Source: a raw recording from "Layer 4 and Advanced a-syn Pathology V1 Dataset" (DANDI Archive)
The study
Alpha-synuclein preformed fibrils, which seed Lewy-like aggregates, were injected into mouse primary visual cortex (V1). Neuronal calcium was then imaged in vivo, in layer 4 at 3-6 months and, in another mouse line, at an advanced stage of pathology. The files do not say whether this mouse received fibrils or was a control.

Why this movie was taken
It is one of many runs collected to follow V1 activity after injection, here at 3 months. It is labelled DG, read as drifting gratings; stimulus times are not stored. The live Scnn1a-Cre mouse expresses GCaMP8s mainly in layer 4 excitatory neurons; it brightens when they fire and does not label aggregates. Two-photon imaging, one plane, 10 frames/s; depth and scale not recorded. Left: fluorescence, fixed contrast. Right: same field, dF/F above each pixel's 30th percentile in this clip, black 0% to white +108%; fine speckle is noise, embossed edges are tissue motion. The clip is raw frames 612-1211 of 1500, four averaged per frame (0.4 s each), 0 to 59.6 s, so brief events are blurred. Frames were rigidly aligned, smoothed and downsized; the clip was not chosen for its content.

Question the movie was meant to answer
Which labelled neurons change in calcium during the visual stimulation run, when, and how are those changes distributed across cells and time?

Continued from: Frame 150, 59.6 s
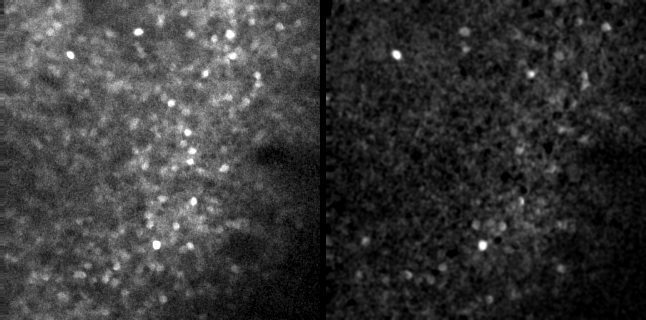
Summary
Layer 4 excitatory neurons receive thalamic visual input, amplify it through recurrent excitation and pass it on mainly to layer 2/3. Spiking admits calcium, which GCaMP8s reports. Activity here was sparse and kept changing hands. A loose group near the lower edge was active at 0 s and had partly faded, cell by cell, by 7.6 s. Other small sets followed until a near-quiet spell at about 17 s. Isolated bursts came at 18.8 and 22.8 s. At 25.6 s many upper somata and their neuropil rose together. One upper-middle neuron stayed raised from 25.6 to about 35.6 s, probably by repeated spiking. The clearest collective episode began in the lower dense band at 36.4 s, reached distant cells by 38.4 s, rekindled at 40.8 s and waned from 44.4 s. Weaker episodes followed, and at 58.8 s three neurons were intense, all still strong at 59.6 s. Beneath these changes, neuropil across the tissue rose and fell about every 4 s throughout. Slight movement affected a few moments (such as 5.6, 36.4 to 37.2, 40.0 and 50.0 s) but does not explain this cycle.

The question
Largely answered for which visible neurons rise and when. Examples are the lower-edge group (0 s), the upper-middle neuron (25.6 to 35.6 s), the dense-band, touching-pair and upper-flank cells (36.8 to 44.4 s), and the late upper and lower neurons (53.6 to 59.6 s). Strong signals are confined to a few cells at a time, scattered or locally clustered, with most neurons near baseline (25.2 s is nearly empty). Onsets are staggered and durations run from about 1 s to more than 10 s. The 4 s cycle of the whole field also appears in four other grating runs of the study, at a similar time from the start of each run, and is absent from a spontaneous run of this mouse, so the shared rises are probably stimulus-driven. About a third of the 90 most active spots (33) follow the cycle beyond their surroundings, against one in the spontaneous run. Without stimulus times no response can be assigned to a grating direction, and the movie says nothing about a fibril effect. Continuously active cells would be hidden by the percentile baseline.

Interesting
1. Shared drive, selective firing: neuropil keeps a 4 s cycle while only a few somata fire on any one rise. This could mean broad subthreshold or local dendritic input that brings only well-tuned cells to threshold. Confidence is high for the cycle and moderate for a visual cause. Stimulus times, with pupil and running recorded, would test it.

2. Touching neurons part ways: in the band pair, dominance passes from one cell to its neighbour between 44.4 and 46.4 s. This could mean different tuning or local wiring. I am fairly confident of the divergence but not of its cause. Aligning traces to grating direction, with neuropil subtraction, would test it.

3. Prolonged firing: the upper-middle neuron stays raised for about 10 s, and a lower-margin cell for longer from 37 s, while neighbours drop out and neuropil falls. Strong tuning, recurrent drive or high excitability could explain it. Confidence is moderate to high that spiking repeats, low about the mechanism. Blank-screen trials and targeted cell-attached recording would help; comparing fibril and control mice would test any link to pathology.

4. Local starts: neuropil in the lower band roughly doubles at 36.4 s, just before somata there fire and while the upper tissue is falling; a much smaller local lift at 48.4 s recruits no neighbours. Recurrent excitation or local input may sometimes fail to reach threshold. Confidence is moderate for the first and low for the second. Imaging thalamic axons alongside a calcium-independent label would test it.

